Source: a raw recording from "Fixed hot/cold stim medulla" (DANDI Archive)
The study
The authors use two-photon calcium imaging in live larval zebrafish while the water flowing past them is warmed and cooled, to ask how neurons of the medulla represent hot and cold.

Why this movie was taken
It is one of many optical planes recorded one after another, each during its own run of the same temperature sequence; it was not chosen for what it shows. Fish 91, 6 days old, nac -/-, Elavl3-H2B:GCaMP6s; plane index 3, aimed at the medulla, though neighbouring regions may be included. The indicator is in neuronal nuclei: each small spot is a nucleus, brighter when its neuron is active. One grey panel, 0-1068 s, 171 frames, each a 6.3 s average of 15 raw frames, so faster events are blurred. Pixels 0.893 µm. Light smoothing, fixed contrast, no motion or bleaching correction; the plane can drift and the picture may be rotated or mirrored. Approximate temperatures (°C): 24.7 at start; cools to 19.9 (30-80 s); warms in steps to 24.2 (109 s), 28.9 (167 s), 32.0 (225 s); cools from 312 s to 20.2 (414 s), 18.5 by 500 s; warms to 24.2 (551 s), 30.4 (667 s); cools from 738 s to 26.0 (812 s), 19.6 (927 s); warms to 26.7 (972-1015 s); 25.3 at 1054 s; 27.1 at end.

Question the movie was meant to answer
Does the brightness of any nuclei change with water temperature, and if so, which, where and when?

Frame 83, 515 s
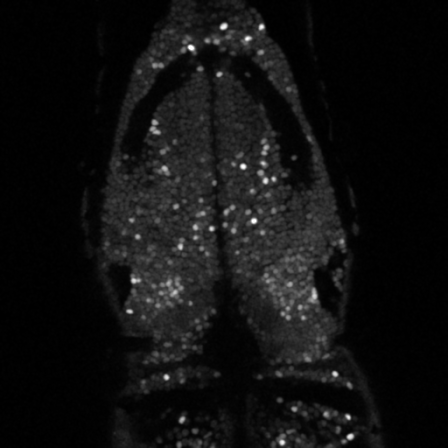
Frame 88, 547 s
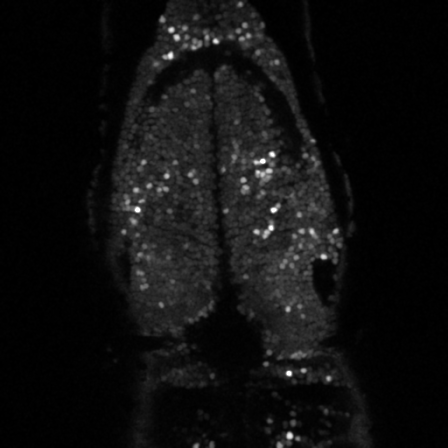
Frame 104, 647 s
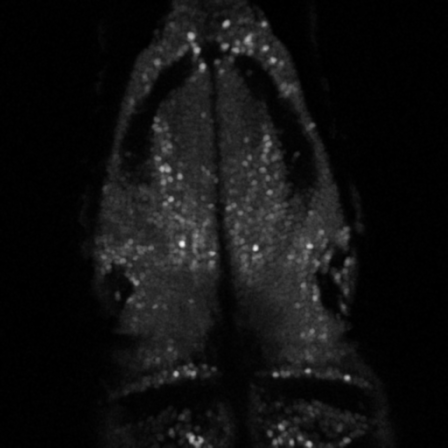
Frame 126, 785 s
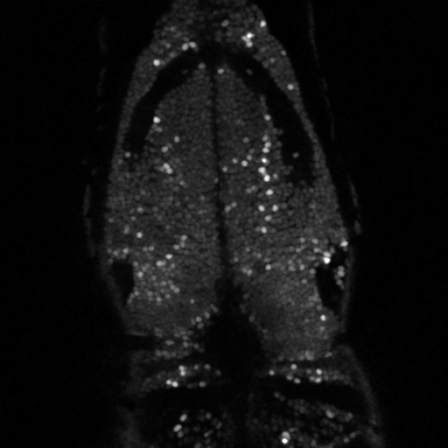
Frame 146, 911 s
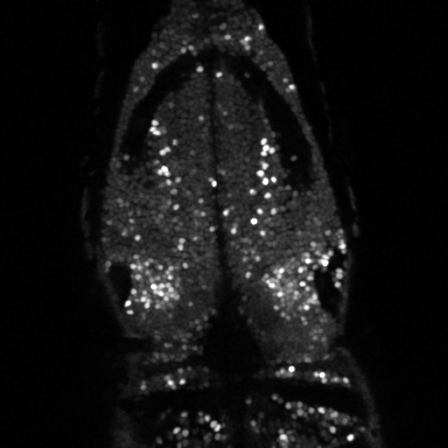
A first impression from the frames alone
Cold-recruited populations shut off at warming onset while the water is still cold. Seen: the paired groups are still active at 484-503 s, drop sharply by 515 s and are near rest by 528 s with almost unchanged anatomy, then fall again at 986-993 s. The first warming (82-107 s) shows the same sequence. Interpolated from the given temperatures, the water at 528 s is about 21-22 °C, colder than the 24-25 °C at which they were intense at 377 s during cooling. Several neighbours hold or brighten at 515 s, so the loss is not general dimming. Inference: activity depends on the direction of change as well as level, through derivative-sensitive input or active inhibition at warming onset. A nuclear indicator decays slowly, so the true shutdown is probably faster than it looks.

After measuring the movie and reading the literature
Cold-activated hindbrain neurons fall silent once warming starts
In a larval zebrafish, two paired groups of cold-activated neurons returned to rest within about half a minute of the start of warming after a long cold spell, while the water was still colder than when they had been active during cooling.

Not tested: 3D registration, measured indicator kinetics and blocking inhibition. Cause is therefore inferred; and the loop fails after the short first cold spell in three of the six movies, main included.

Two dense paired groups of nuclei beside the lateral pockets light up in cold water. The claim that they shut off at warming onset while the water is still cold is correct for the long second cycle. At 528 s (about 21.6 °C) both are at hot baseline, yet at 377 s, cooling through 24.3 °C, they were more than twice as bright. Between frames matched for temperature and depth, 58 of 60 nuclei were brighter on cooling, 0.409 against 0.141. Those pairs cross cycles; within cycle 2, 125 of 138 whole-plane cold nuclei agree at a weaker depth match.

The plane moves with temperature, so focus was the main danger. The fall is complete by frame 85, before the large shift, with anatomy correlating at 0.98 from frame 80. A slow nuclear indicator bends the loop the other way (inference). A late thermometer fits worst in 24 of 24 held-out tests, and signals rise to within a frame of the listed reversal at 80 s.

With independently selected nuclei, the second-cycle loop appears in five of five other movies, including two other fish, from 68/97 to 269/324 and 274/311 nuclei, though depth matching is poor in two. The third cycle shows it in four of five. The first shows it in three of five, and fish 95 reverses (40/123).

The cause is less certain. A cold drive measured against a reference that adapts over tens of seconds predicted held-out cycles better than level plus rate of change in 22 of 24 tests. It lost in cycle 1 for the main regions and for fish 95. Its expected fade during steady cold is modest once depth is matched: excess signal falls to 0.76-0.80 in cycle 2 and does not fall in cycle 3. My earlier larger fade was inflated by focus. The decline steepens about sevenfold at warming, but a separate warming term added nothing in four of five traces and a little in fish 71. So dependence on recent history or change is supported; active inhibition at warming onset is neither needed nor excluded.

Adapting cold responses are known: mouse lamina I neurons fade in maintained cold (PMC8374708), and zebrafish brain cells have been read as coding cold level or falling temperature (PMC10310322). What remains is the equal-temperature loop after long cold in zebrafish, not found in print, with no source paper to check. It is a sound but expected new case of a known kind.

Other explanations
1. Level plus rate of change (the first reader's idea). For: wins 2 of 24 held-out tests, close in several. Against: loses 22 of 24. 0.25.
2. Inhibition specific to warming onset. For: the fall steepens about sevenfold at warming, and in the regions there was no depth-matched fade before warming in cycle 3. Against: adding a warming-only term gave no gain in 4 of 5 traces and a small one in fish 71 (held out 0.857 to 0.889). Neither needed nor excluded; imaging cannot test it. 0.15, and it may coexist.
3. Focal plane drift. For: focus moves with temperature in every movie, exaggerates the apparent fade in the hold, and confounds cycle 1. Against: frames 80-85 hold depth (correlation 0.98) while the signal falls to baseline, and pairs matched at 0.98 keep a two- to threefold difference. As sole cause 0.03.
4. Listed temperature late relative to the fish. For: a lead near 18 s narrows the loop. Against: worst in all 24 tests, and signals rise until 75-82 s, within a frame of the listed reversal at 80 s. As sole cause 0.05; a few seconds' lead is possible.
5. Slow nuclear indicator. A lag makes warming look brighter than cooling, opposite to the loop (inference). It may explain the narrow or reversed cycle 1.
6. Bleaching: rejected as the signal returns at 900-970 s.

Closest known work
PMC8374708 (opened), nearest: mouse spinal lamina I projection neurons respond to innocuous cooling, fade in maintained cold and respond again to cooling from a cold baseline. Same: an adapting cold response in a central somatosensory population. Differs: species, site, much faster ramps, absolute end temperature stressed, rate found unimportant; no equal-temperature loop in the passages read.
PMC10310322 (opened): larval zebrafish, nuclear GCaMP6s, random laser heating. A cluster (4) follows falling temperature and another (12), mostly hindbrain and midbrain, absolute cold. Same: animal, method, and level- and change-coding. Differs: heating only, 10 s history, no long cold holds.
PMC8996001 (opened): gradual cooling raises calcium in zebrafish pretectum and hindbrain; no warming loop in the passages read.
PMC10624821 (opened): fly second-order neurons coding rate of change in either direction.
PMC4843090 (opened): insect cold receptors excited by cooling, inhibited by warming.
PMC6007327: a recalled guess at Haesemeyer 2018, not in the collection.
Left as new: the equal-temperature loop after long cold in zebrafish hindbrain-plane recordings.

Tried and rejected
First registration script failed, replaced. Level only, free lead, and level gated by warming were fitted and did worse. My first estimate of a 35-40% fade in the cold hold came from unmatched frames and is withdrawn; depth-matched it is about 20-25% in cycle 2 and none in cycle 3. Nuclei in the first repeat test were selected on the cycle being tested; repeated with selection from other cycles. Some fits reached parameter limits. Could this come from processing? The 6.3 s averages blur timing but cannot create a loop over tens of seconds; sampled frames have at most 0.2% saturated pixels, which would shrink the bright values; one contrast is used for the whole movie; the movie is a single plane, uncorrected for depth, hence the matching. I undid the display gamma but worked from 8-bit frames, not raw data. No 3D registration, measured indicator kinetics or inhibitory block was possible. The region is not assigned to a named nucleus.

